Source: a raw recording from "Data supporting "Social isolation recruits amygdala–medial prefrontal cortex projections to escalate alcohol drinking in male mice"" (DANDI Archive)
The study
The authors ask how social isolation and the pathway from basolateral amygdala (BLA) to medial prefrontal cortex affect alcohol drinking and neural responses to alcohol and social contact in male mice.

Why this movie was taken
It is one of many recordings, before and after 14 days of isolation, with or without optogenetic stimulation of BLA axon terminals. This one is after isolation, without stimulation: freely moving male C57BL/6J mouse M1-3 in its home cage. The protocol is 5 min habituation alone, then 5 min with a novel juvenile, added roughly 30 s before this clip and present throughout; contact times are not stored. One-photon miniscope, GRIN lens, prelimbic cortex; GCaMP7f brightens when a neuron is active. BLA neurons carry Chrimson-tdTomato, not driven here. Left: background-filtered fluorescence. Right: rise above each pixel's 25th percentile in this clip, a difference in raw units, not dF/F. Clip 0 to 59.7 s, 200 frames about 0.3 s apart, each averaging 3 raw frames. Fixed contrast; motion and bleaching not corrected, so shifts can mimic signal. Scale not recorded; view may be rotated or mirrored. Excerpt chosen without regard to content.

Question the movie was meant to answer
Does activity of prelimbic neurons change while an isolated mouse is with an unfamiliar juvenile, and if so, when and in which cells?

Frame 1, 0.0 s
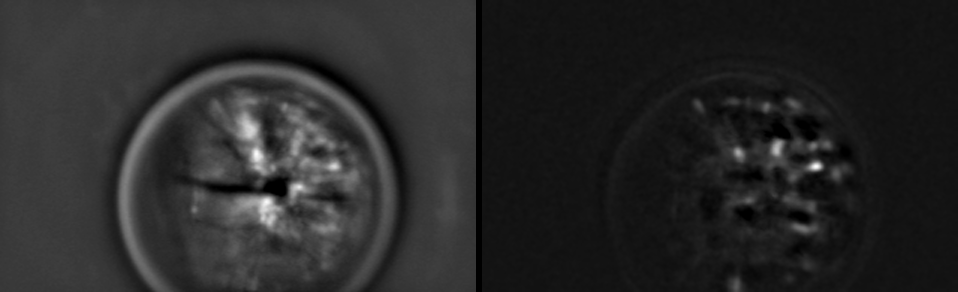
Prelimbic cortex is a prefrontal area where excitatory pyramidal neurons, held in check by local interneurons, combine input from the thalamus, hippocampus and basolateral amygdala (PMC8313241) to help steer social and motivated behaviour. When one of these neurons spikes, calcium enters through voltage-gated channels and binds GCaMP7f, so a burst appears as a fast brightening that fades as calcium is cleared. In one in vivo assay the signal halves in about 0.3 s (PMC10060165); prolonged firing or slow clearance stretches that. The amygdala axons carrying Chrimson are not driven here, so any activity comes from the mouse's own circuits. The juvenile has been in the cage for about 30 s, and the test is whether particular neurons change their firing in its company after 14 days of isolation.

Labelled tissue fills mainly one side of the lens view, crossed by dark branching bands that are probably blood vessels absorbing the light. Against each pixel's low level, a handful of compact, soma-sized spots stand out, the strongest near the lens edge on the densely labelled side, consistent with a few neurons carrying raised calcium while most stay quiet. Several bright spots lie beside dark patches. The tissue is within a small fraction of a cell's width of its usual position, so displacement is a weak account of them; a cell that is silent now but active for much of the clip would also look dark against its own baseline. One frame cannot link any of this to social contact.

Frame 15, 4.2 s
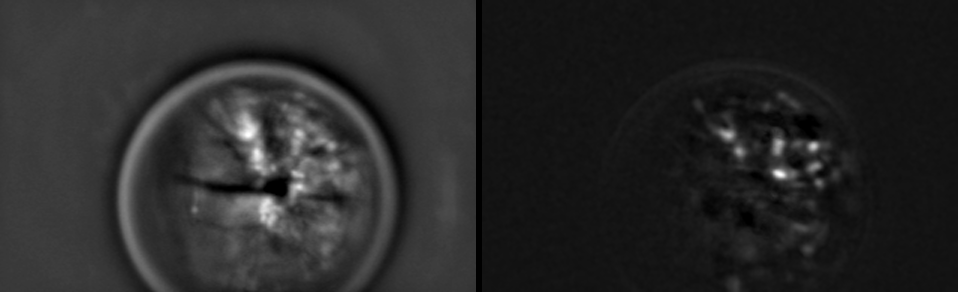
A different set of prelimbic neurons becomes active over these four seconds, rather than the whole population rising together. The cell that began brightest, near the lens edge, fades gradually to about half, while a neighbour strengthens by 2.1 s. Two further sources then appear: a compact one nearer the middle of the labelled tissue, soon the brightest, and an elongated one by the branching vessels, perhaps two adjacent cells or a soma with its dendrite. Both emerge around 2.4 to 2.7 s and are at their brightest by about 4 s. That climb over more than a second means calcium keeps entering after onset, so each cell probably fires several times. Persistence alone would say less, because the fading cell needs about 4 s to lose half its signal.

The lens rim jolts at 2.7 s, probably from a head movement, but the tissue itself moves by only a few per cent of a cell's width and the new spots keep growing after the rim settles by 3.6 s, so calcium is the better explanation for both. The dark patch beside one steady central spot fills in smoothly while that spot stays in place, as if a neighbouring cell that was silent begins to fire. Whether contact or movement recruited these cells is unknown.

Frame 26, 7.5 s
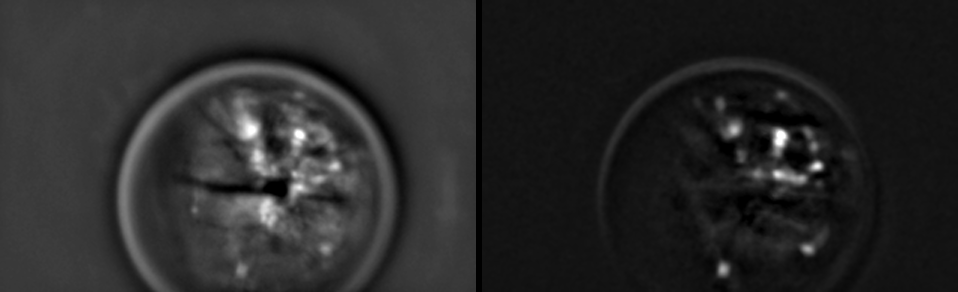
Activity spreads to prelimbic neurons beyond the first cluster while several earlier sources stay active. Across the large dark vessel, two isolated, soma-sized cells brighten from faint at 4.2 s to distinct by 6.0 s, and the one nearer the cropped edge is strongest at 7.5 s. GCaMP7f rises within a fraction of a second of a burst, so this climb over seconds probably means firing that continues or builds up. Both climb smoothly through the changes at the lens rim and stand out in the filtered fluorescence, which favours calcium over displacement, though slow focus drift remains possible.

In the first cluster, the steady central spot gains an upper lobe, rising where a dark patch lay, while its lower lobe fades until about 6.6 s and then recovers. Opposite time courses in the two lobes point to two neighbouring cells. The elongated source by the branching vessels fades from 4.2 s as a rounded cell just beside it brightens at 6.6 to 7.5 s. The central core also extends into a band: a neighbour on its outer side triples in brightness between 6.3 and 7.5 s, a burst-like rise, so at least one further cell probably joins it. Nothing here ties this recruitment to contact with the juvenile.

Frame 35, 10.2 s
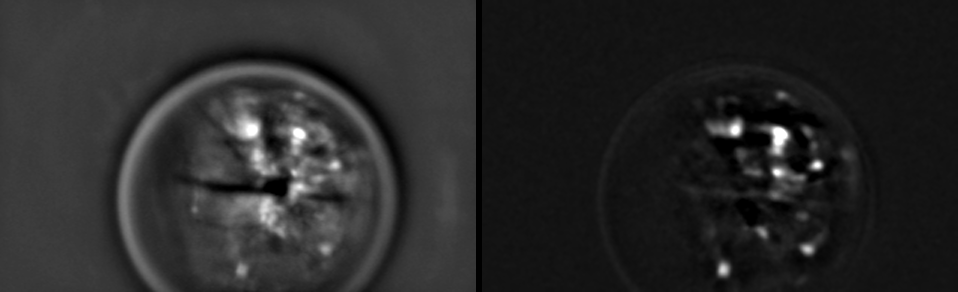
A rounded prelimbic neuron that had only begun to brighten by 7.5 s climbs steadily to about 9.5 s and is still bright at 10.2 s, so it is probably firing repeatedly and accumulating calcium. Its rise continues while the lens rim stays offset and outlasts the rim's realignment, which favours activity over a passing shift. The two-lobed source beside it also strengthens and broadens, its core near the display's ceiling. The central band loses much of its side extension by 9.0 to 9.6 s while its compact core persists, as if one cell keeps firing and its neighbours quieten. The two isolated cells across the vessel go on brightening, by about 40% in the one nearer the cropped edge by 9.6 s and about 20% in the other by 10.2 s, so their firing continues.

Darkening around the active cluster deepens. Even an isolated bright cell in this recording gains a faint dark surround, so much of this is a halo of the background filter and cannot be read as inhibition or vessel dilation. The rounded cell's sideways tail appears within about a second. It begins as the rim moves, but the tissue shift is far smaller than the tail, so a neighbouring cell or a process of the same neuron probably becomes active. Contact remains unknown.

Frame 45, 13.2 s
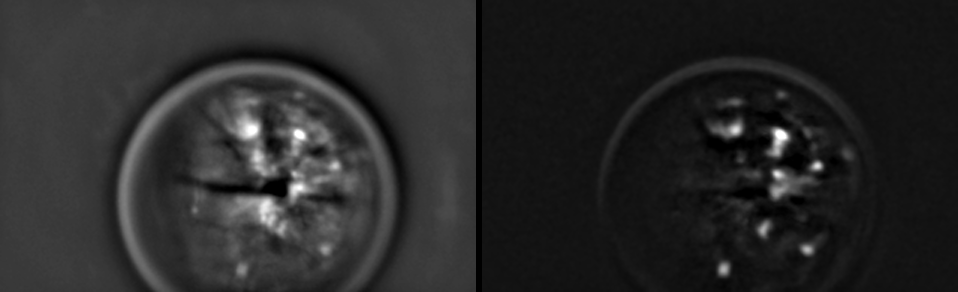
One prelimbic cell near the central vessel probably becomes active as others quieten. Across the vessel from the main cluster, a compact, slightly elongated source strengthens between 10.2 and 11.4 s, then dims to about two-thirds by 13.2 s. That rise and slow decline suit a burst followed by calcium clearance. It starts near a change at the lens rim, but the tissue moves by under a tenth of a cell's width, far too little to create the source.

The rounded cell declines over these three seconds, consistent with less firing and calcium being pumped out, whereas its two-lobed neighbour stays strong. Such different time courses argue against a shared brightness change. The rounded cell's tail peaks at 10.8 s and then fades smoothly while the rim first swings back and then holds, the course of a calcium signal; it is probably a neighbouring cell or a process, not shifted tissue.

A diffuse glow by the vessel strengthens to about 13 s after the streaks of 10.8 s have vanished. Its soft edges suit out-of-focus cells and neuropil, although sharp vessel borders here make it more sensitive than other sites to small shifts. The two isolated cells pass their peak and begin to dim, and no change can be tied to contact.

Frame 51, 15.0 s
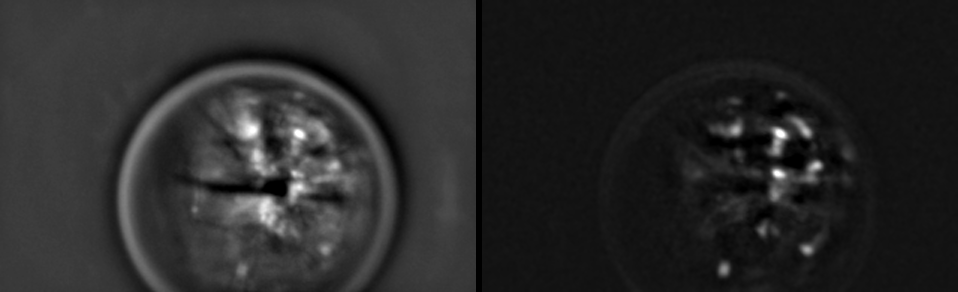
The prelimbic cell that became active across the vessel is probably falling quiet. It dims steadily from 13.2 to 14.7 s, continuing a smooth decline that takes about 3 s to halve its signal, so its firing may taper, or calcium may simply be cleared slowly after the burst. At 15.0 s a second spot appears beside it, about a cell's width away, while the first stays in place; a neighbour beginning to fire fits better than one cell split by movement. The rounded cell also fades further, while the two-lobed source and the compact central core stay bright, again arguing against uniform dimming.

A curved band beside the two-lobed source brightens progressively from about 13.2 s and is strong by 15.0 s. It is long and thin for a single soma, so it could be an active dendrite, or two or more cells lined along a vessel. Its smooth rise over two seconds is much larger than the slight tissue movement could produce, so I favour calcium over displacement. The isolated cell nearest the cropped edge dims slowly.

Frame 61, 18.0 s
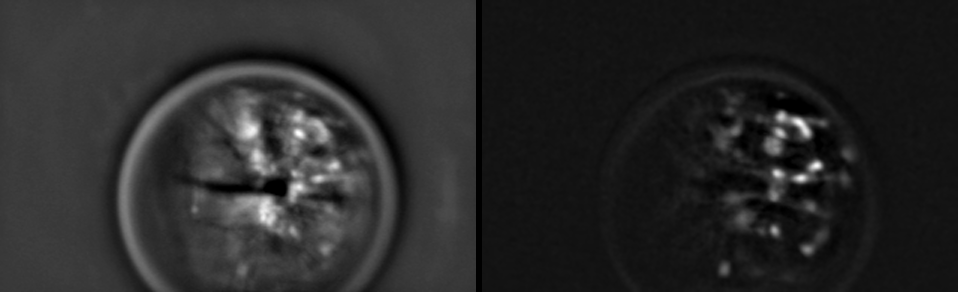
Activity probably passes between neighbouring prelimbic neurons. In the pair across the vessel, one member fades while the other brightens by about 15.9 s and stays bright, so the two are adjacent cells with their own timing.

Beside the compact central core, a blurred band condenses into a bright, soma-sized source between 16.5 and 17.1 s and persists to 18.0 s, while the core dims modestly. It lies where the core's side extension was brightest at 7.5 s, so the same neuron is probably firing again, its signal doubling in under a second. The cell farther along also strengthens, whereas the isolated cell nearest the cropped edge fades, so the population shares no single rise.

The two-lobed source dims gradually, its upper peak shrinking as its lower lobe becomes a soft disc, and a diffuse spot appears at 17.1 s. These could be deeper cells activating; new faint streaks leave a small focus change possible. The curved band keeps brightening smoothly through small changes at the rim, and a compact spot brightens at its upper end, which suits continuing activity in a process or a row of cells.

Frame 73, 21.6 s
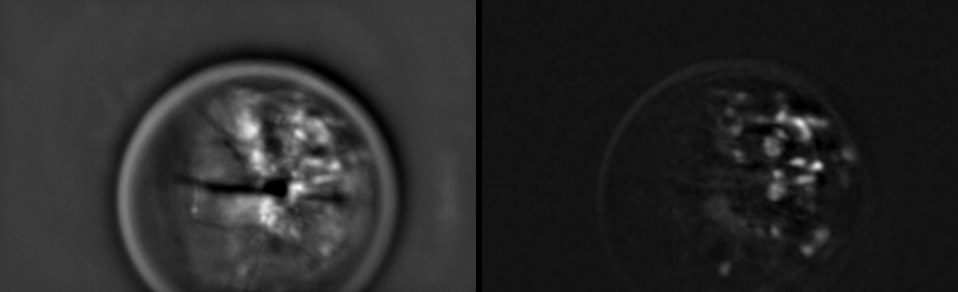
Another prelimbic neuron probably joins the active group while the compact central core quietens. Beside the strong cell farther along from the core, a source barely visible at 18.6 s climbs steadily to about 20.7 s and stays bright. It rises both while the lens rim is aligned and through the jolt at 20.4 s, which suits repeated firing and accumulating calcium. It emerges where a dark patch lay, as expected of a cell that had been silent. The core fades gradually through the interval, by about 40%, so its firing has probably tapered. The neuron recruited at 17.1 s remains active but dimmer.

Across the vessel, the pair's recently active member weakens and the isolated cell nearest the cropped edge keeps fading, while a cell near the far lens edge strengthens slowly until about 20.4 s and then levels off. The population still shows turnover, not a shared rise.

The curved band peaks near 19 s and then dims smoothly, losing about a fifth by 21.6 s, the gentle fall of a calcium signal after firing eases. The soft disc persists through the jolt, making a purely momentary focus change less likely. Contact remains unknown.

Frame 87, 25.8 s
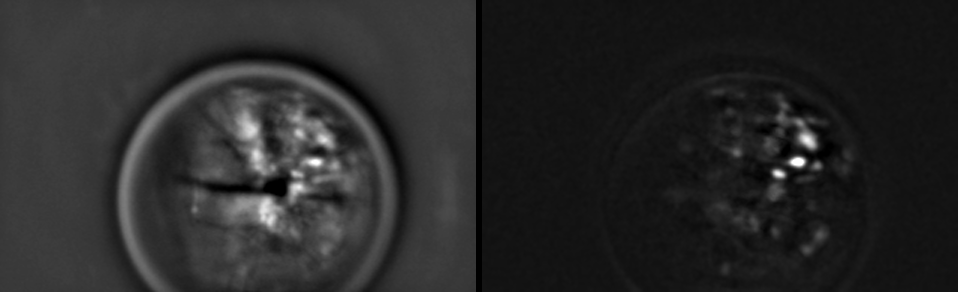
Prelimbic activity becomes concentrated in about three neighbouring cells while many others quieten. The cell beside the formerly strong one doubles in brightness from 22.2 to 23.7 s, then stays intense and clear in the filtered fluorescence too, so it is probably firing in a sustained run. The formerly strong cell fades alongside it. Nearer the central vessel, a compact cell that was dim through 24.3 s jumps by 25.2 s and holds, the rapid onset expected of a burst. It lies at the position of the central core, which is therefore probably firing again.

The lower end of the curved band swells into a soma-sized source from 23.7 s while its upper arc dims. The two parts now have opposite courses, so the band holds at least two sources, with an active neuron at its lower end.

The soft disc and the cells across the vessel dim gradually, as calcium signals do once firing eases, and the tissue hardly moves, so displacement explains little of this. The three neighbours start at different times, and shared input, local excitation or coincidence could explain their overlap. Contact remains unknown.

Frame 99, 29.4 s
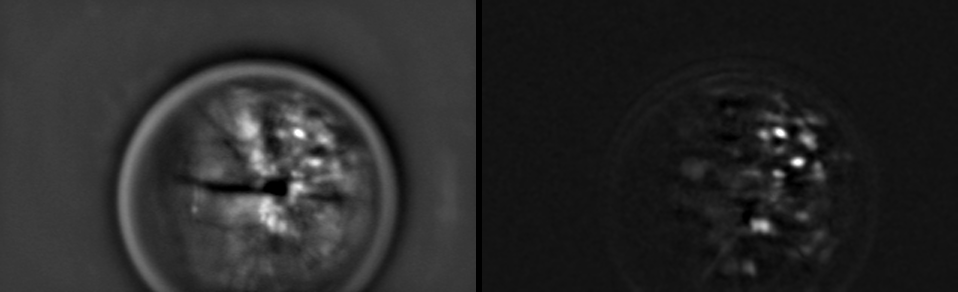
Firing returns to one prelimbic neuron in the main cluster while two of the three cells that dominated at 25.8 s quieten. The cell, faint at 26.4 s, climbs to strong by 27.6 s and stays bright to 29.4 s, in the filtered fluorescence too. It sits at the upper lobe of the earlier two-lobed source, so it is probably the same neuron in a second bout. It holds through the lens-rim changes at 28.2 to 28.8 s, and from about 28 s a cell right beside it starts to climb as well. The soma-sized source at the curved band's end dims from about 26.4 s and the central core fades gradually, while the compact cell between them remains the brightest, so the whole cluster is not simply dimming.

Across the vessel, one cell rises within about 0.6 s at 26.4 s, as a burst would, and remains active. From 28.5 s a second source emerges beside it, at the position of the earlier pair, and nearly matches it by 29.1 s. The first stays in place, so two overlapping cells firing in turn explain the widened shape better than displacement. A broad, soft spot in weakly labelled tissue from 27.0 s may be a deeper, out-of-focus cell or neuropil. Contact remains unknown.

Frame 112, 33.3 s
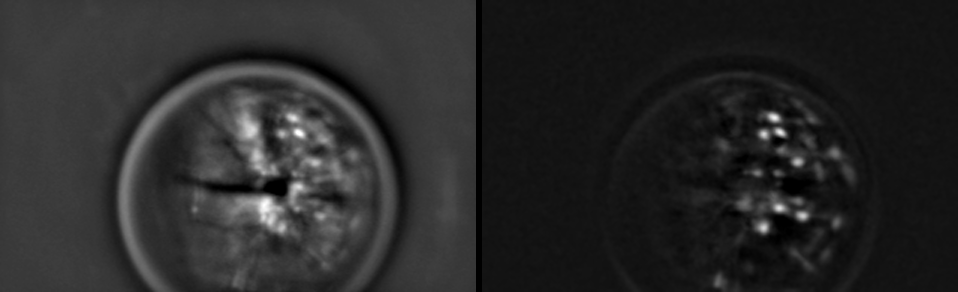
Activity shifts from the two prelimbic neurons that dominated the main cluster at 29.4 s to several cells on both sides of the central vessel. Those two fade gradually without going dark, so their firing is probably tapering, while the cell beside one of them climbs until 31.5 s. Toward the lens edge, a neighbour that was a faint smear becomes a distinct soma-sized source by 32.1 s and is among the brightest cells by 33.3 s.

Across the vessel, one cell climbs from faint at 29.4 s to strong by 31.2 s and holds, and another between it and the vessel follows at about 32.1 to 33.3 s. These staggered, lasting rises suit repeated firing by separate neurons. The second member of the overlapping pair peaks near 30.3 s, then declines. The shape rounds up because the first member fades beneath it, so one cell probably takes over from the other.

A soft glow beside the vessel rises from about 32.5 s. It grows by far more than the small tissue shift could produce, so deeper or out-of-focus tissue there is probably becoming active. The arcs near the lens edge, where the image is distorted, are harder to interpret. Contact remains unknown.

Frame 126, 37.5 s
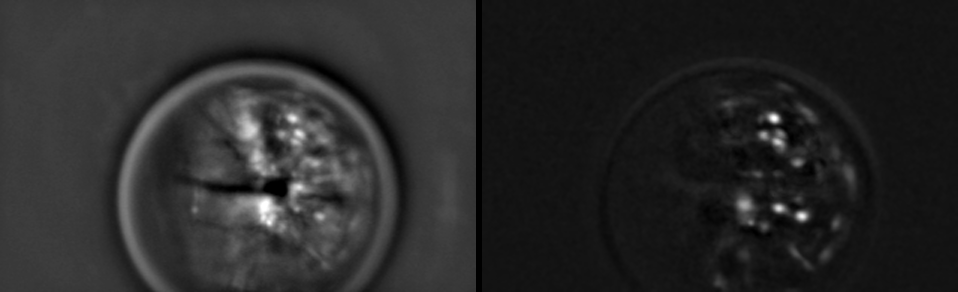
A large, soft-edged source beside the central vessel probably reports a burst in prelimbic tissue. It is modest at 33.3 s, climbs to a peak around 34.8 to 35.1 s, then fades more slowly through 37.5 s, as expected when calcium enters during firing and is then cleared. It is about half as wide again as the sharp somata, so it may be a deeper, out-of-focus neuron or several cells and neuropil active together.

In the main cluster, an elongated source appears below the neighbouring pair by 33.9 s and strengthens to a clear spot by about 36 s. It lies where part of the two-lobed source fired early in the clip, and the dark patch it replaces is that site while silent, so a neuron there is probably firing again. The brightest cell toward the lens edge remains active.

Across the vessel, the cell farthest from it dims steadily from 33.9 s while two neighbours stay bright, so firing probably tapers in that cell alone. Contact remains unknown.

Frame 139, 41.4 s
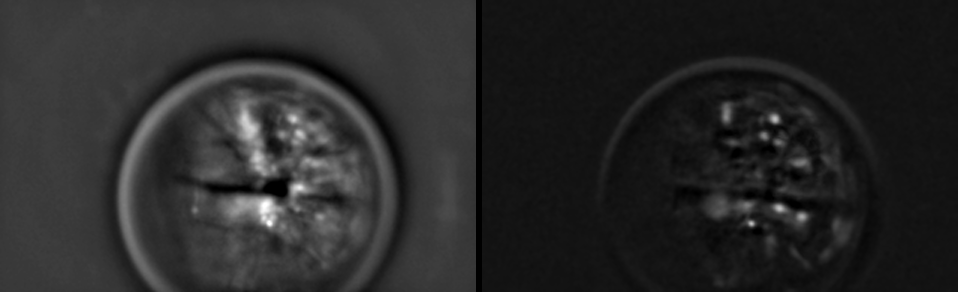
The slow burst beside the central vessel winds down as a dimmer, broader patch of prelimbic tissue next to it probably becomes active. The large soft source keeps fading, its signal spent over several seconds, while the patch appears by 38.7 s in weakly labelled tissue and persists to 41.4 s. Its blurred edges suit out-of-focus cells or neuropil. It lasts through several rim shifts, but the clear darkening of the vessel at 41.4 s shows that movement adds to its contrast there.

Just below the fading source, a small, sharp cell strengthens until about 39.6 s and then holds, favouring continued firing. In the main cluster, the brightest cell and the group beneath it dim gradually without going dark, so their firing is probably tapering. Across the vessel, the two sustained cells remain active, the outer one more weakly.

An elongated streak beside the main cluster brightens briefly at 38 s and again, more strongly, from 40.8 s. The lens rim lies in opposite positions in these two episodes, so no single displacement explains both; an obliquely viewed soma or a process firing twice is more likely. Contact remains unknown.

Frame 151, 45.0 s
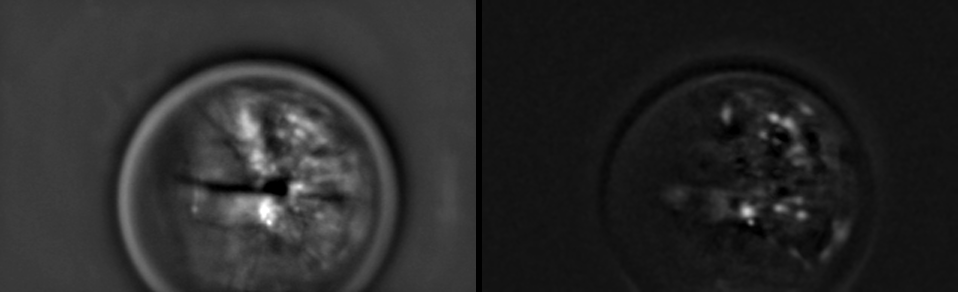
A prelimbic source beside the central vessel probably fires a new burst while the broad soft patch next to it quietens. The source is modest at 43.2 s, then climbs steadily to become the brightest in view by 45.0 s, in the filtered fluorescence too. It is more compact than the earlier slow burst and lies more than half a cell's width from it, and the earlier site goes on fading as it rises, so it is probably a neighbouring cell. Its rise continues through opposite rim changes at 43.8 and 44.4 s, which favours accumulating calcium over movement. The broad patch dims from about 43.2 s.

In the main cluster, a source beside the still-active bright cell emerges as a faint arc at 43.8 s and is strong by 45.0 s. Its steep rise suits a neuron or process starting to fire. The dark patch it curves around is the site of cells that fired strongly earlier in the clip and are now silent, below their own baseline, so no vessel widening or tissue shift is needed. The elongated streak fades after 43.2 s. The two sustained cells across the vessel persist, somewhat dimmer. Contact remains unknown.

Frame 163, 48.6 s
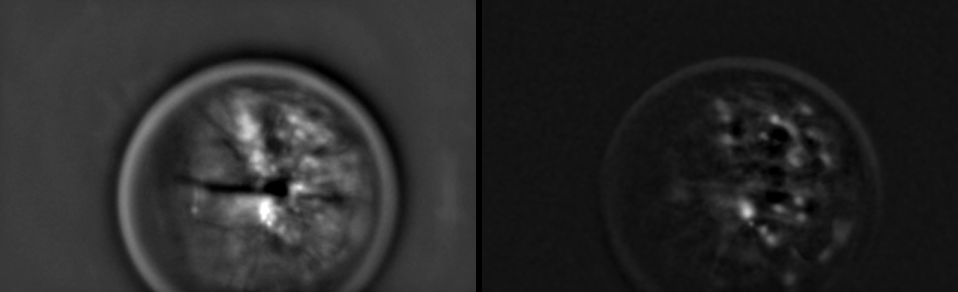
Two neighbouring prelimbic neurons probably join the activity beside the central vessel. Just beyond the small, sharp cell next to the bright source, one soma-sized cell goes from barely visible at 46.2 s to strong by 46.8 s, the abrupt onset expected of a burst. A second appears between them by 47.4 s, at the position of the overlapping pair's second member, so that cell is probably firing again. Both persist to 48.6 s, though the first is dimmer than its peak, and the tissue there also brightens in the filtered fluorescence. The dark patch that shrinks meanwhile is that site changing from silent to active.

The bright source stays strong. Its elongation at 48.6 s comes from a second source brightening beside it from about 48.3 s, where the slow burst of 35 s was centred, so the tissue that fired then is probably becoming active again. The two sustained cells across from it dim further, as does the broad patch.

In the main cluster, the source that strengthened at 45.0 s stretches into a thin arc and fades gradually, as after a burst. The dark patch beside it deepens as cells that fired there earlier lose their remaining calcium. Contact remains unknown.

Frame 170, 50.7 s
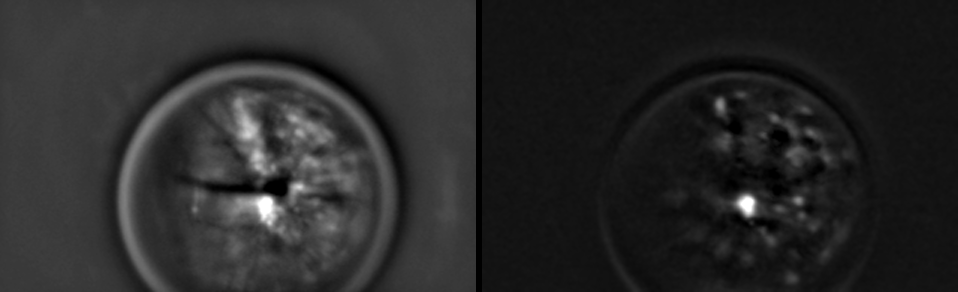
Prelimbic tissue beside the central vessel probably fires a strong burst while its recently recruited neighbours quieten. Next to the source that has been bright since 45 s and holds steady, the adjacent site that began to rise at 48.3 s climbs continuously, overtakes it by 49.2 s and reaches an intense peak at 50.1 to 50.7 s, clear in the filtered fluorescence too. The climb continues through a rim shift and new streaks along the vessel and holds when the rim moves again at 50.7 s and the streaks vanish, so calcium is the better explanation. The elongated shape rounds up because this second source, at the place of the slow burst of 35 s, now dominates.

The two small cells that joined around 47 s fade smoothly, as expected after brief bursts.

Across the vessel, near the lens edge, a faint elongated source becomes a compact soma-sized one by 49.8 s and stays so, suggesting a newly active neuron. The softer spot beneath it peaks at 49.2 to 49.8 s, then weakens. Contact remains unknown.

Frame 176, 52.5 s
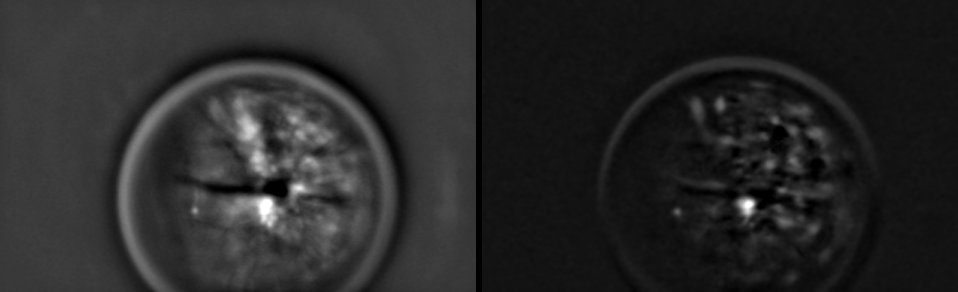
A previously quiet prelimbic neuron probably switches on while the strong burst beside the central vessel winds down. Toward the lens edge, beside a compact cell that is slowly dimming, an elongated source is barely visible at 51.6 s and climbs steadily to 52.5 s, when it also shows in the filtered fluorescence. Most of this rise precedes the large rim shift at 52.5 s, so calcium entry during repeated firing fits better than movement. Its length suggests an obliquely viewed soma or one with its dendrite.

In the main cluster, a small source beside the soft disc emerges by 51.9 s and persists, perhaps another recruited cell.

The bright source shrinks gradually from about 51.3 s, consistent with less firing and calcium clearance; its sharper drop at 52.5 s accompanies vessel streaks and mottling, so displacement contributes. A tiny point in weakly labelled tissue also brightens from 51.9 s, but it looks small for a soma and its identity is uncertain. Contact remains unknown.

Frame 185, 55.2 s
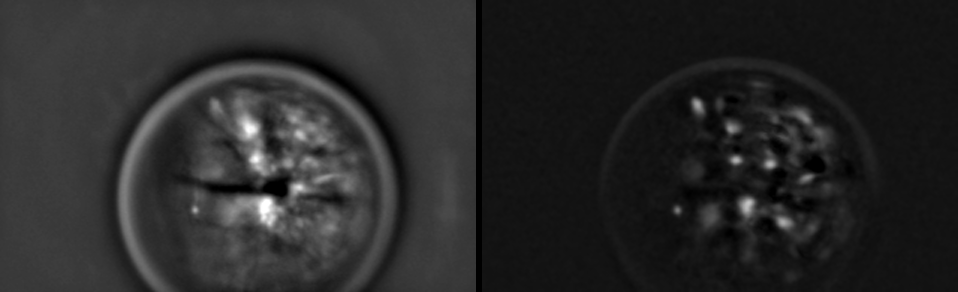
Several prelimbic neurons probably fire in succession as the burst beside the central vessel keeps winding down. Across the vessel from it, one soma-sized cell appears by 53.4 s, peaks around 54.0 s and then dims slightly. A second strengthens from a modest level by 54.0 s and holds, and a third goes from faint at 54.6 s to bright by 55.2 s. On the burst's own side of the vessel, a fourth cell, beyond it, brightens to a peak at 54.0 to 54.6 s and becomes one of the strongest. The first and last rise just after the largest rim jolt, which may mark a head movement, but the tissue moves by only a small fraction of a cell's width, so bursts are more likely than realignment. The third switches on after most of that movement and also shows in the filtered fluorescence.

Two broad, soft patches in weakly labelled tissue also appear, by 53.4 and 54.0 s. Both soon decline, the second faster, suggesting out-of-focus cells or neuropil with separate time courses. The elongated source near the lens edge becomes brighter and more compact as its neighbour dims, supporting continued firing. Contact remains unknown.

